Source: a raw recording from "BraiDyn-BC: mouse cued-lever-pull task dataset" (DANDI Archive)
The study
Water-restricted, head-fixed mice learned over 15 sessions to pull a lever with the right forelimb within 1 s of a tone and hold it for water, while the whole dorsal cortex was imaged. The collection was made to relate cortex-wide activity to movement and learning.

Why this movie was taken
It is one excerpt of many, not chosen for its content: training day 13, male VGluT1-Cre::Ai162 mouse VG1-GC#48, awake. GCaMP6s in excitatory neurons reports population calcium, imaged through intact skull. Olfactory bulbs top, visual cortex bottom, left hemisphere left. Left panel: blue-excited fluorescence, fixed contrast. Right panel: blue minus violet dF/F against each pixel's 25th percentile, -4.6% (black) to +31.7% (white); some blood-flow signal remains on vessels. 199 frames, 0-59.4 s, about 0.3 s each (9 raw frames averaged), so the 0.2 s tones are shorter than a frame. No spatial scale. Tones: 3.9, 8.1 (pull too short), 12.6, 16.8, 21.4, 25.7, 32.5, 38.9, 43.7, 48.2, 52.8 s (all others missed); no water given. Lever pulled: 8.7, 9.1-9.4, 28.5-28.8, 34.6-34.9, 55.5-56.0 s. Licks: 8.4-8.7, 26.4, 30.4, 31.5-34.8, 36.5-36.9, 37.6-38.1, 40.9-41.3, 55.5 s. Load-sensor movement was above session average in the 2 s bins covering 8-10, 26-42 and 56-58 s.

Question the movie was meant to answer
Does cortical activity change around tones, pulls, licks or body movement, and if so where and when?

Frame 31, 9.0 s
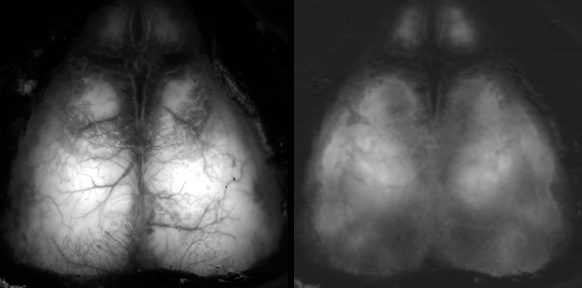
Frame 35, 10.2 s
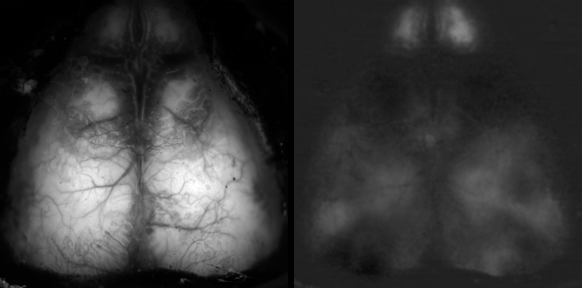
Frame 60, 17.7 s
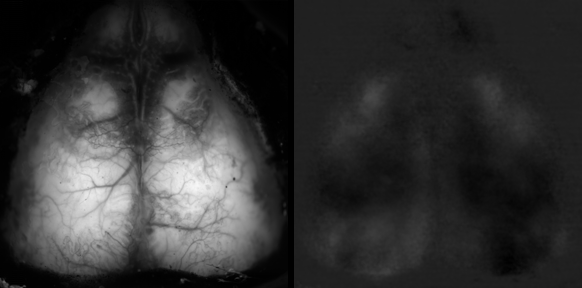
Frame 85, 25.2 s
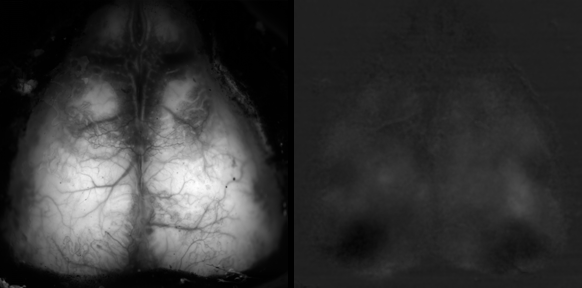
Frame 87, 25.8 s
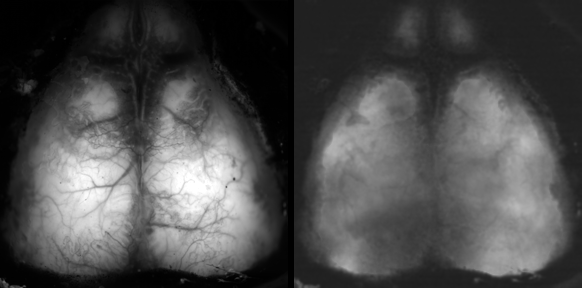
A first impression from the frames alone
The midline venous flash goes with physical action, not with cortical activation as such. Seen: the sinus brightens around licks, pulls or body movement (8.4, 28.8, 32.1-35.1, 39.0, 55.8 s). It stays dark in broad or medial activations with no logged action (3.3, 16.8, 20.1, 51.9-52.5, 59.4 s), although cortex at 51.9 s looks much like 55.2-55.8 s. The frontal surface veins behave differently: they darken after both the action-free burst (53.1 s) and the pull (57.0 s). Known: neural activity drives delayed local hyperaemia, and body movement can change venous pressure and brain position. Inference: there are two vascular signals, a delayed neurovascular one after any burst and a prompt mechanical or venous-pressure one tied to trunk or abdominal effort. The sinus could then serve as an internal movement marker when video is missing. The 26.4 s event is a partial exception, with a lick and movement but only a faint flash.

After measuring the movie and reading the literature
Midline brain vein brightens at licks and pulls
In four mice, the large vein along the midline of the brain brightened within about a second of most lick or lever-pull onsets (46 of 54 in five movies), as expected if it briefly holds less blood, but not at 15 bursts of cortical activity without a logged action.

Tests that could not be run come first: no pressure, muscle recording, video, raw violet frames or calcium-insensitive indicator was available, so the cause is untested. One test came out against the reading: during action, flash size rises with cortical amplitude in three of five movies (rho 0.70-0.89), so the vein and cortex are not independent.

What is seen is narrower and firm. The superior sagittal sinus brightened at 46 of 54 lick or lever-pull onsets in five movies from four mice. The same measure never passed in 137 action-free windows from three of these movies, nor at 15 action-free cortical peaks (main 9, and 5 and 1 in two others). In a sixth movie, the same mouse with no licks and very brief pulls, only 2 of 7 onsets passed and action could not be decoded (AUC 0.61). In the main movie itself 4 of 7 onsets pass; the pull at 28.5 s and licks at 30.3 and 36.3 s do not.

The brightening is present in blue and in violet inferred from the two panels, and its map follows the sinus and its tributaries. Less absorbed light suggests less blood in the vein; this is inference. Movement of the brain relative to the sinus remains the main rival: fitted shift and blur predict under 0.5% contrast against 5-13%, yet the same traces can statistically account for 13-70% of it.

The first reader's wider wording fails in parts. Movement without licks or pulls gave no flash in the few clean windows (25, two movies) and is untested in the main movie. The frontal veins also brighten first, and darken later clearly in only two of six movies. As a marker, violet contrast gives AUC 0.91-0.93 in five movies, above every circular shift, but cortex alone gives 0.67-0.86, and with cortex regressed out the sinus falls to 0.61-0.87.

Could processing have made it? Averaging nine frames cannot create action locking, though it hides order within 0.3 s. The unscaled blue-minus-violet subtraction explains why the flash survives in the right panel, and hides it at 26.4 s. Damping of dim pixels would distort violet, so dim pixels were excluded. Each movie is one minute of one session, so frequency across sessions is unknown.

The nearest paper opened, PMC11931294, reports an early haemoglobin fall in veins draining to this sinus at locomotion onset. The source text read does not report the effect. What remains new is licks and pulls, the midline sinus itself, and simultaneous calcium. It is a new case of a known kind.

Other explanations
1. Image shift, focus change or brain movement relative to the sinus (about 0.15). Against: a shift-plus-blur fit on hemispheric vessels predicts 0.06-0.43% contrast, against 5.3-12.6% observed. For: a free regression on the same shift and blur traces explains 13-70% of sinus blue contrast in these five movies, and predicted contrast correlates 0.5-0.8 with the flash in four of them, though -0.27 in main. Vein emptying would itself mimic blur. Not ruled out.

2. Common size of movement driving both cortex and sinus. This fits the positive event correlations and is compatible with the main account; no movement-amplitude trace at frame rate was available.

3. Calcium light from parasagittal cortex as sole cause (about 0.04). Against: centred violet change, 0/15 action-free peaks. For: the correlations above.

4. Delayed neurovascular hyperaemia (about 0.02): wrong sign and too early.

5. Venous congestion (about 0.04): wrong sign unless oxygenation dominates.

6. Licking alone. Long pulls without logged licks flash in 16130877 (for example +3.9 at 9.9 s, +4.2 at 17.7 s), but unlogged licks cannot be excluded. Pull-only onsets at 28.5 s in main (+1.0) and 7.5 s in 16130948 (-0.5) do not flash.

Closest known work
Nearest: PMC11931294 (Eyre et al. 2025; opened). Total haemoglobin falls early in veins draining into the sagittal sinus and in meningeal veins at locomotion onset, before the cortical rise. Same: prompt action-locked venous loss separate from hyperaemia. Differs: running, spectroscopy over barrel cortex, no neural signal; the venous fall did not scale with event size, whereas here it rises with cortical amplitude in three of five movies. Left as new: licks and lever pulls, the midline sinus itself, and simultaneous cortical calcium.

PMC4181491 (Gao and Drew 2014 abstract; opened): most dural vessels constrict during locomotion while pial vessels dilate. Differs: two-photon diameters, running. Their later pressure paper was not found; known here only as cited in PMC11931294.

PMC12119086 (opened at search terms): GFP rises at locomotion onset through haemodynamic occlusion; the authors suspect the sagittal sinus contributes in ACC. Differs: cellular imaging, sinus not measured.

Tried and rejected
Node-only violet amplitude: the node lies mostly in the damped range. Whole-sinus damping correction: unstable with 3-11 quiet frames in three movies. My earlier claim that the flash is largely regardless of cortical amplitude: dropped after a check. My earlier count of 25 action-free peaks: 10 came from the movie in which the sinus hardly flashes, so 15 are informative. Peak-picking bias: the same measure on action-free windows averaged +0.04, -0.06 and -0.76 in three movies and +0.27 in 16130880. Load-sensor regression: violet coefficients -0.05 to 0.43, but the load is in 2 s bins, and its raw correlation with violet contrast reaches 0.59 in main and 16130948. Not possible here: raw violet frames, video, EMG, intracranial pressure, a calcium-insensitive indicator, vein diameter.

